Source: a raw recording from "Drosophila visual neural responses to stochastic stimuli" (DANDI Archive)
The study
The authors use two-photon microscopy to image neurons of the motion-detection circuit in the optic lobe of living fruit flies viewing visual stimuli. They alter ion channel expression in single cell types to ask how input timing relates to the speed tuning of motion detection.

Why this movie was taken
It is one of many recordings of CT1, an inhibitory amacrine cell, in control and manipulated flies. This female carries RNAi against the calcium channel cacophony in CT1. CT1 expresses GCaMP6f, which brightens as calcium rises. One grey panel shows fluorescence (excitation 930 nm). The clip covers 0 to 59.69 s in 195 frames, about 0.31 s apart, each averaging 4 raw frames (7241-8020 of 11577), so faster changes are blurred. Times assume 13 Hz; a series header says 3 Hz, taken to be an error. Frames appear already motion-corrected, which can leave black margins and jumps; bleaching is uncorrected and contrast is fixed. Scale, orientation, the part of CT1 imaged and the stimulus during this clip are not recorded. Stripes or uniform flicker are probably stray stimulus light. The excerpt was not chosen for its content and may be uneventful.

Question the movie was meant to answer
How does the calcium signal in CT1 behave over time during visual stimulation when cacophony is targeted by RNAi?

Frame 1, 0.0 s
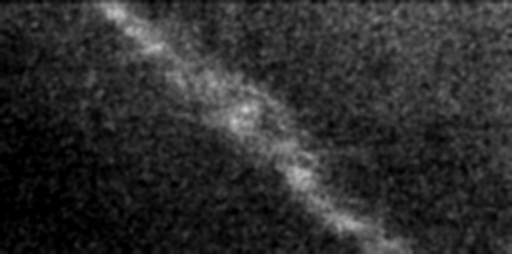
CT1 is a single giant GABAergic amacrine cell in each optic lobe, and the oblique band crossing the field is probably a slice through one of its two sheet-like arbors, in medulla layer M10 or lobula layer Lo1. From other work, CT1 places a terminal in nearly every visual column. Thin neurites isolate these terminals electrically, so each acts as a local unit. In M10 they follow brightness increments and inhibit T4 dendrites; in Lo1 they follow decrements and inhibit T5, so their timing helps shape direction selectivity.

Cacophony is the pore-forming subunit of the fly's Cav2 calcium channel, which admits calcium on depolarization and triggers transmitter release. The RNAi should reduce it in CT1, though how far is unknown here. The experiment asks whether visually driven calcium signals then become smaller, slower or otherwise altered.

At this moment GCaMP6f reports modest, uneven signal along the arbor. A few small clumps, in the widened middle and farther along the band, stand out above dimmer neurite and are probably terminals or clusters of them. Their brightness could reflect higher calcium, more indicator or more membrane in focus, so one frame cannot separate rest from response.

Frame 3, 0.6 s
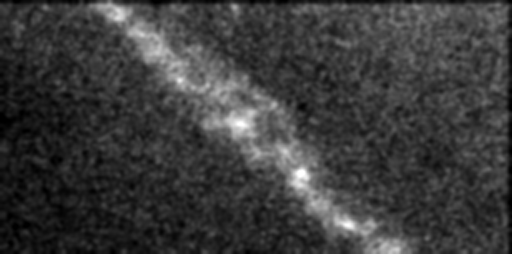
CT1's arbor brightens along its whole visible length over these 0.6 s. The upper stretch, the central cluster, the compact spot just beyond it and the clumps farther along the band each gain roughly a quarter to a third above background, about half of it within the first 0.3 s. Calcium is probably rising in many terminals at once, as expected if a change in drive reached many columns together. Electrically isolated terminals could rise in step simply by sharing that input, without a signal spreading through the cell. If so, some calcium entry survives the cacophony RNAi, through leftover Cav2 or other channels.

The arbor also sharpens slightly, so a small focus change may add to the gain, and the background beyond CT1 flickers, perhaps from stray stimulus light. Neither easily explains a shared rise of about 30 percent that stands above that background. A single rise cannot show what triggered it, and a fall and recovery with the arbor's detail unchanged would be more convincing.

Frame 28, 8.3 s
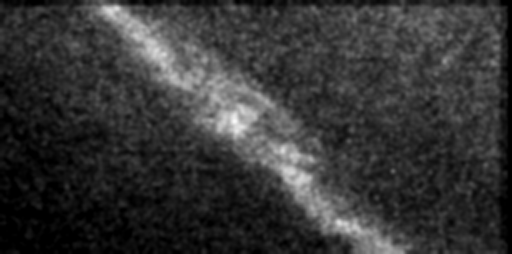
CT1 finishes its rise by about 1.5 s, more than half again above its starting level, and then holds a calcium plateau for the rest of this interval. The arbor stays within about 10 percent of that level, with a shallow sag near 6.5 s and a return by 7.7 s, and no wave travels along it. Because the signal never falls back to where it began, the opening brightening was a real step between two levels and not part of this fluctuation. GCaMP6f would fade within about a second without calcium, so entry must be continuing through residual Cav2 or other channels, and the higher level may be CT1's tonic state.

The upper clumps, cluster, spot and far terminals keep nearly the same relative strength, so separate column terminals show little sign of going their own way. At 8.3 s the spot and cluster smear into their neighbours, but the arbor as a whole keeps its signal, so this is a moment of blur and not a calcium change. The stripes, probably stimulus light, appear only after the rise is under way and are gone by about 7 s. The plateau barely changes when they come or go.

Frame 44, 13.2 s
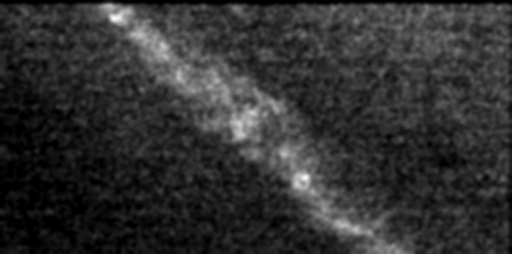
CT1 holds its plateau through most of these 5 s and then begins to lose signal along its whole length. The compact spot is distinct again right after the smear at 8.3 s, so that loss was blur. The arbor is strongest near 9.5 to 10 s, wavers by about 10 percent until 12.9 s, and by 13.2 s has dropped to about 80 percent of its usual level. The upper arbor, central cluster, compact spot and far terminals fall by similar amounts, so this looks like less calcium entry in many columns together and not a few terminals falling silent.

Focus explains the drop poorly, because the terminals keep their fine detail as they dim. The ring that the spot seems to form at 13.2 s is probably grain in a dimmer image and not an indicator-free centre. The stripes return near 12.3 s, shortly before the drop, which would suit a visual effect, but one coincidence cannot show it. The effect of cacophony RNAi remains undetermined.

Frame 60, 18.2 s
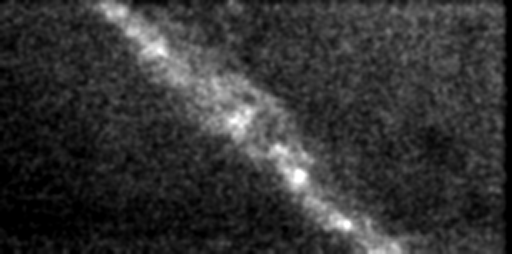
CT1's arbor passes through two shared lows and recovers from both, with no lasting change. The fall bottoms near 13.5 s, and the signal is close to its plateau again from 14.8 to 16.0 s. It then drops by nearly a third within 0.6 s, stays low at 16.6 and 16.9 s in the central cluster, compact spot and both ends of the band together, and is fully restored by 17.5 to 18.2 s. Falls this deep, shared by terminals that are electrically isolated, suggest that many columns lost excitatory drive or were inhibited together. Residual Cav2 or other channels could carry the recovery, and both steps are within GCaMP6f's speed.

Loss of focus is an unlikely cause, because the terminals keep their pattern and sharpness at the second low. The tissue shifts only slightly, though a change in depth that spares fine detail cannot be excluded. The ring seen at 13.2 s does not persist, which fits grain. The stripes are present through both lows and end near 17.2 s, when recovery has already begun, so they do not time these changes clearly. The repeated recovery argues against steady bleaching.

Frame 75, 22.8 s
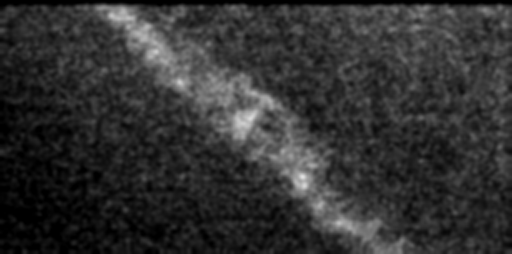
CT1 holds a strong calcium plateau until about 22.2 s and then falls quickly, losing a quarter of its signal by 22.8 s. The plateau has only shallow dips, such as one near 19.7 to 20.0 s. In the fall, the central cluster, compact spot, upper arbor and far terminals fade together, as expected if entry through residual Cav2 or other channels dropped in many columns at once. The stripes, absent since about 17 s, reappear at 22.2 s, and the fall begins in the next 0.3 s. That would suit suppression of CT1 by a new stimulus, but the stripes' earlier appearance near 1.5 s was not followed by a fall.

The tissue shifts sideways between 22.2 and 22.8 s, yet the terminals keep their detail, so lost focus explains little of the drop.

A thin strand borders a dim gap beside the central cluster at 20.3, 22.2 and 22.8 s, and it keeps its signal while the terminals lose theirs. If it is a CT1 neurite, calcium may be falling first in the terminals. The gap may hold unlabelled neurites of other cells.

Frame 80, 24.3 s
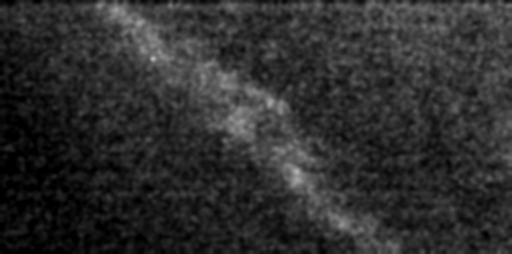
CT1's arbor keeps losing signal over these 1.5 s and reaches about half its plateau level by 24.3 s. The fall is gradual and shared: the central cluster, compact spot, upper arbor and far terminals all end near the same fraction of their earlier strength. Calcium is probably declining in many columns together as excitatory drive or channel opening falls. GCaMP6f usually decays within several hundred milliseconds, so a fall spread over about 2 s would mean waning calcium entry, not just indicator lag after one brief event.

The strand bordering the gap loses much less, so the decline is strongest in the terminals. The background tissue does not dim, so less laser light is not the cause, and the terminals keep their detail through 24.0 s. They soften and the tissue shifts only at 24.3 s, when most of the fall is over. A change in depth is therefore a weak explanation, though tissue movement does accompany the fall. Stripes are present throughout. The timing fits a visual effect, but nothing here ties the fall to cacophony RNAi.

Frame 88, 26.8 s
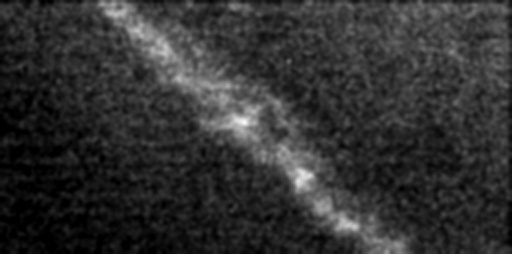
CT1's arbor sits on a flat floor at about half its plateau until 26.2 s, then recovers sharply along its whole length. The floor is steady to within a few percent for nearly 2 s, as if calcium had settled at a lower level with entry and extrusion balanced. In the next 0.3 s the central cluster, compact spot, far terminals and upper arbor all jump by about a third, and they are higher still at 26.8 s, still short of the plateau. Many columns are probably being driven together again, with entry through residual Cav2 or other channels outpacing extrusion. The recovery also rules out bleaching as the cause of the preceding fall.

Focus is now a weak rival, because the cluster, spot and terminals keep the same pattern and detail at half brightness as they had before the fall. The strand bordering the gap is still near its lowest at 26.5 s when the terminals have already jumped. A depth change should have moved both at once, so this lag favours real calcium dynamics, faster in terminals than in neurite. The stripes are present on the floor and during the jump, so they do not mark the recovery.

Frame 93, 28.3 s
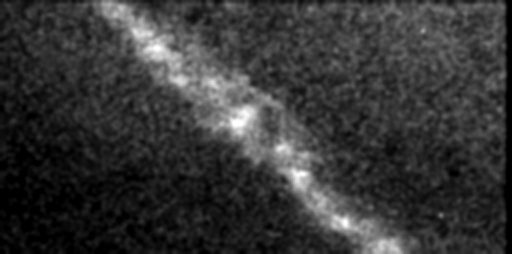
CT1's arbor completes its recovery and ends slightly above its usual plateau. The rise pauses at 27.1 s, when all the terminals slip by about 5 percent and look a little softer, then continues through 27.7 s to full strength by 28.3 s. The pause is too small to separate a brief lull in drive from slight blur. From its first jump after 26.2 s the recovery takes about 2 s, longer than GCaMP6f needs to rise, so calcium entry through residual Cav2 or other channels was probably building up or repeating.

The compact spot, central cluster, upper arbor and far end climb together, and the small differences between them do not last from one frame to the next. The strand bordering the gap trails them, still below its usual level at 27.7 s when the terminals are close to theirs. The stripes stop near 27.1 s, after the recovery has begun, so their ending did not start it. The effect of cacophony RNAi remains undetermined.

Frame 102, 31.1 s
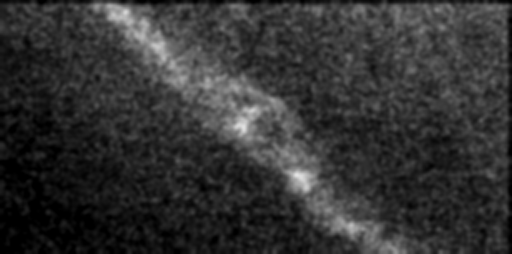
CT1's arbor stays on its plateau until about 30.5 s, strongest near 28.9 s with a small dip at 29.5 s, then dims along its whole length and is down by about a fifth at 31.1 s. The central cluster, compact spot, upper arbor and far terminals fall together, and the small clump beside the gap fades into the surrounding neurite. The spot looks somewhat brighter than its neighbours in the last frame, but it has lost nearly as much as they have.

If this is calcium, entry through residual Cav2 or other channels is dropping in many columns together and extrusion is lowering the level, at a pace GCaMP6f could follow. The gap and its bordering strand stay recognizable and the terminals keep their detail, so blur does not explain the fall. No stripes are present, unlike in the fall that began at 22.2 s, so the light that makes them is not needed for CT1 to lose signal. Neither a visual cause nor an RNAi effect is shown.

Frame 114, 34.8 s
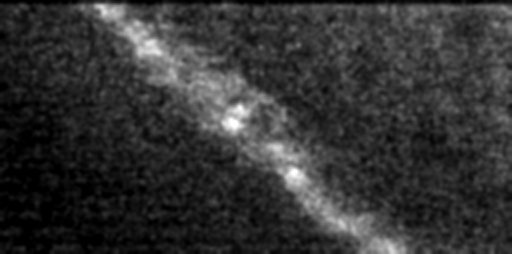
CT1's arbor reaches its low at 31.7 s, near 60 percent of its plateau, and then recovers along its whole length in one step between 32.0 and 32.3 s. A rise this quick is within GCaMP6f's reach and could mean that many columns resumed calcium entry together, through residual Cav2 or other channels. The signal sags again at 32.9 s in all the terminals, then climbs back and is steady from about 33.8 s.

The upper arbor, cluster, spot and far terminals share both recoveries, and the brief differences between them are no larger than frame-to-frame scatter. At 34.8 s the cluster resolves into two points, probably neighbouring terminals, beside a clear gap. The strand bordering the gap stays low after the terminals have returned, as it did from 26.5 s.

The stripes reappear at 32.3 s, in the same frame as the main step. At 22.2 s their return came with a fall, so the stripes alone do not predict the direction of CT1's change. Different stimuli could act oppositely, or the coincidence could be chance. An RNAi effect is not shown.

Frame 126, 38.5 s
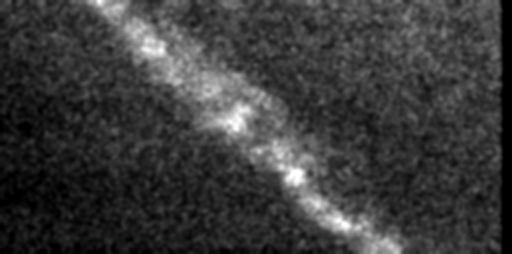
CT1's arbor holds a strong, nearly steady signal throughout these 3 s. It sags by about 5 percent near 36.0 s and then strengthens a little, with the cluster, compact spot, upper arbor and far stretch all near their highest from 36.6 to 37.8 s. If this is calcium, entry through residual Cav2 or other channels is balancing extrusion in many columns at once, because GCaMP6f would fade within such a period without continued entry. A level this stable, reached again after each low, may be CT1's tonic state under the conditions of the recording.

The small gain at 36.6 s comes with a tissue shift, so movement may contribute to it. The cluster's two points return at 36.6 to 37.2 s, which supports reading them as neighbouring terminals. The strand bordering the gap is also back to full strength by 37.2 s. The signal stays high after the stripes fade near 37 s, so stray light is not sustaining it. An RNAi effect remains undetermined.

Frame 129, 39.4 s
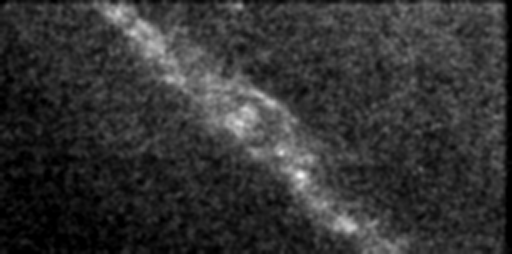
CT1's arbor loses the signal it had held for several seconds. The level is still strong at 38.8 s, then falls along the whole band by 39.1 s and further by 39.4 s, with the central cluster, compact spot and far terminals all dimmer by about a quarter. If this is calcium, entry through residual Cav2 or other channels has dropped in many columns together, and extrusion is clearing it at a pace GCaMP6f could follow.

Blur explains this fall poorly. The terminals keep their detail, and the strand bordering the gap is crisp at both 38.8 and 39.4 s and keeps its signal while the terminals fade, as at 22.8 s. That is expected if calcium drops first or mainly in terminals. A small depth change could still favour the strand over the terminals.

The compact spot looks ring-like at 39.1 s but solid before and after, so this is probably image grain and not an indicator-free centre. No stripes are present during the fall. No link to vision or RNAi is shown.

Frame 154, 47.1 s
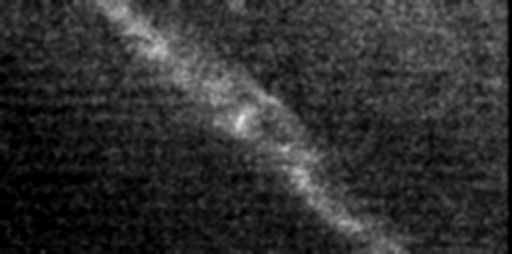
CT1's arbor reaches a low near 40.3 s, at about 60 percent of its plateau, recovers most of the way by 41.5 s and fully by 43.4 s. It holds there through 45.8 s and then dims along the whole band by 47.1 s. If this is calcium, many columns raised it together, and because GCaMP6f fades within about a second, repeated or sustained entry through residual Cav2 or other channels must have kept it high.

The late fall is shared. The compact spot sinks almost to the level of its neighbours and the cluster keeps a bright streak, but their losses are similar, about a third and a quarter. The strand bordering the gap stays strong at 40.3 and 47.1 s, when the terminals are weak, so again it loses less or loses later. Fine detail is nearly unchanged through both falls, which argues against blur.

The stripes are present from about 42.2 to 47.1 s, beginning when recovery is nearly complete and spanning both the plateau and the next fall. They accompany either state, and no visual response or RNAi effect can be inferred.

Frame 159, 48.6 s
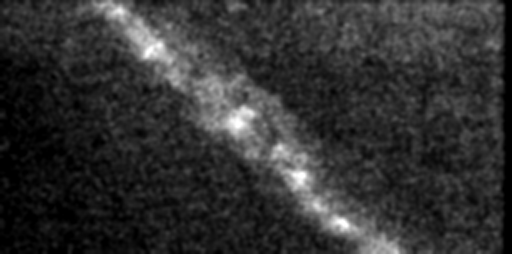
CT1's arbor reaches its low near 47.4 s, at about 60 percent of its plateau, then regains a strong signal along its whole length by 48.6 s. The far terminals begin to recover at 47.7 s, and the largest step comes by 48.0 s, when the compact spot, central cluster and upper arbor brighten together; the cluster and upper arbor gain further afterwards. If this is calcium, many columns have resumed entry together through residual Cav2 or other channels, at a pace GCaMP6f can follow.

The tissue moves slightly during the main step, but the terminals are about as detailed at the low as after it, so refocusing explains little. The strand bordering the gap is no stronger at 48.6 s than at the low, although the terminals have fully recovered. At 26.5 and 32.3 s it also trailed them, which suits slower calcium in the neurite than in the terminals. The stripes vanish between 47.1 and 47.4 s, just before this recovery, but the recoveries at 26.5 and 32.3 s came under stripes. Neither a visual response nor an RNAi effect is shown.

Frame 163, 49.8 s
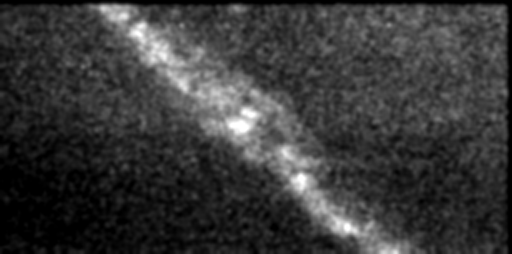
CT1's arbor holds the signal it regained, varying by less than 10 percent through 49.8 s. Calcium entry through residual Cav2 or other channels is probably continuing in many columns, because GCaMP6f would otherwise have faded. The slight dip at 49.5 s and the gain at 49.8 s are no larger than the scatter on earlier plateaus, and the strand bordering the gap does not rise and fall against the terminals. It has returned to its usual strength by 48.9 s, a little after the terminals.

At 49.8 s the cluster again splits into two points, supporting neighbouring terminals. The tissue has shifted, and the background around the cluster and upper arbor is brighter, probably from stimulus light adding to their signal. The compact spot, where the background is darker, gains nothing. The final brightening is therefore not good evidence of a response, or of what cacophony RNAi changed.

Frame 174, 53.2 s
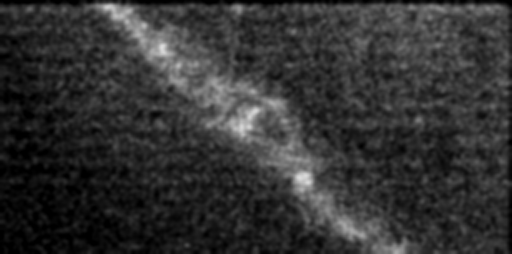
CT1's arbor keeps its strong signal until about 52.6 s, then dims along most of its length by 53.2 s, losing about a quarter. The central cluster, compact spot, upper arbor and far terminals fade together, and the small clump beside the gap merges into the neurite. If this is calcium, entry through residual Cav2 or other channels has dropped in many columns, and a fall over 0.6 s is within GCaMP6f's decay. The background flickers between about 50 and 52 s while the arbor stays well above it, so stray light does not set the level.

The terminals keep their detail as they dim, and the strand bordering the gap is clear at 53.2 s beside weak terminals, as in earlier falls, which makes real calcium loss more plausible than blur. The compact spot still looks bright and rounded, but it has lost about as much as the cluster.

The stripes return near 52.3 s and the fall starts within about 0.6 s, as it did after 22.2 s. Their returns at 32.3 and 42.2 s were not followed by such a fall, so any visual cause remains unproven, and no RNAi effect is shown.

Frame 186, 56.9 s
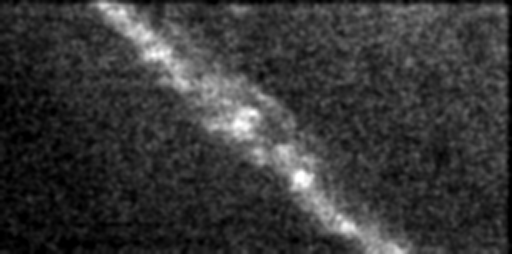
CT1's arbor finishes the fall that began near 52.6 s, reaching about half its plateau at 54.5 s, then recovers along its whole length by 55.7 s and holds a strong signal to 56.9 s. The compact spot fades into the neurite with the rest. If this is calcium, entry waned in many columns and then resumed together through residual Cav2 or other channels. A fall of nearly 2 s would mean slowly declining entry, not just GCaMP6f decay, and the later plateau would need continued entry.

The strand bordering the gap stays traceable at the low, losing about a fifth while the terminals lose half. It is still reduced at 56.0 s, when the terminals are fully back, and catches up only near 56.3 s. A depth change should not delay one part of the arbor behind another, so this supports real calcium changes that are faster in terminals. The terminals smear somewhat at 54.5 s, but they are sharp through most of the fall, so focus contributes little, although the tissue does shift during the recovery. The stripes are present through both the low and the recovery, so they do not set the level. Neither a visual cause nor an RNAi effect is shown.

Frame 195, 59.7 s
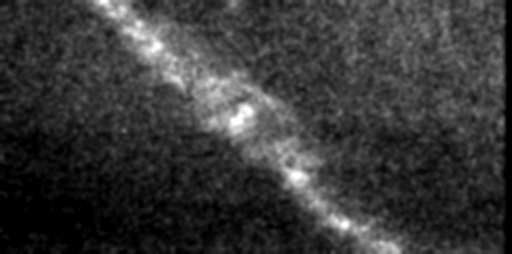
CT1's arbor keeps the strong signal it regained by 55.7 s through to the end of the clip, with only a slight softening near 57.8 s and no lasting change. If this is calcium, entry through residual Cav2 or other channels must be continuing or recurring in many columns, because GCaMP6f would otherwise fade within about a second. The stripes end near 57.5 s and the signal is similar before and after, so stray light does not sustain it. The final plateau is as high as those near 20 and 30 s, so neither bleaching nor calcium run-down has accumulated.

The cluster resolves into two points again at 59.7 s, supporting neighbouring terminals. The compact spot looks ring-like at 57.2 s, but similar small rings appear beside it at 58.5 and 59.7 s, so image grain is a likelier explanation than an indicator-free centre.

The shared falls and recoveries seen earlier, with detail preserved and the strand lagging, fit real calcium changes better than defocus. Without a stimulus record or a control fly in this recording, the cacophony RNAi effect stays undetermined.

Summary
CT1 is one giant GABAergic amacrine cell per optic lobe. In other work, its column terminals act as local units, and they contact T4 dendrites in the medulla and T5 dendrites in the lobula (PMC6338461, PMC8371135). The arbor here is probably a slice through one of these layers. Its GCaMP6f signal sits on a stable plateau that is interrupted by shared falls, with no wave travelling along it.

After a rise over the first 1.5 s, lows come near 13.5 and 16.6 s (about 25 to 30 percent below the plateau), 24 to 26.2 s (half), 31.7, 40.3 and 47.4 s (about 40 percent below) and 54.5 s (nearly half). Each is followed by recovery, and the plateau is as high at 59.7 s as at 20 s, so there is no progressive loss.

All terminals fall and recover together and by similar fractions. At the lows the arbor keeps its fine detail and the background tissue does not dim, so simple blur or lost excitation is unlikely. Calcium entry through residual Cav2 or other channels probably varied in many columns at once. Small tissue shifts accompany most lows, so movement of the fly, or a depth change, remains possible.

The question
The movie answers this only in part. In this RNAi fly, CT1 keeps a high, stable signal that drops by up to half for one to four seconds and returns. Calcium signals are therefore not abolished, though how far cacophony was reduced is unknown.

The stripes, probably stimulus light, alternate roughly 5 s on and 5 s off, and so offer a partial stimulus clock. CT1's lows keep no fixed relation to it: falls follow stripe onset at 22.2 and 52.3 s, but at 32.3 s the signal rises, and the low at 40.3 s comes without stripes. One control recording from CT1 in the lobula, with the same alternation, changes level with nearly every stripe period, being lower when stripes are present. A second control does not follow it, and shows brief shared dips of its own. Stimuli and imaged layer may differ, so the irregular timing here cannot be credited to cacophony RNAi.

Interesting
1. The later falls begin about 6 to 8 s apart (22.5, 30.8, 39.1, 46.5 and 52.9 s), out of step with the 10 s stripe cycle. They could reflect a changing behavioural state or stimulus content that the stripes do not reveal. Confidence that the drops are real calcium changes is moderate; confidence in a rhythm is low. Stimulus logs, a record of leg or body movement, recordings in darkness and a calcium-insensitive red marker in CT1 would separate these.

2. Terminals that should be electrically isolated change almost in unison. Their differences are little more than frame noise, so a shared input is likelier than separate column inputs or uneven knockdown. Confidence is moderate. Local stimuli with fast volumetric imaging, alongside tagged cacophony, would test it.

3. A thin strand beside the dim gap loses less than the terminals and follows them by roughly 0.3 to 0.9 s, for example at 26.5 and 56.0 s. It may be a CT1 neurite in which calcium changes more slowly, though it could be another labelled process. Confidence in the lag is moderate and in its identity low. Faster imaging and comparison with electron microscopy would help.

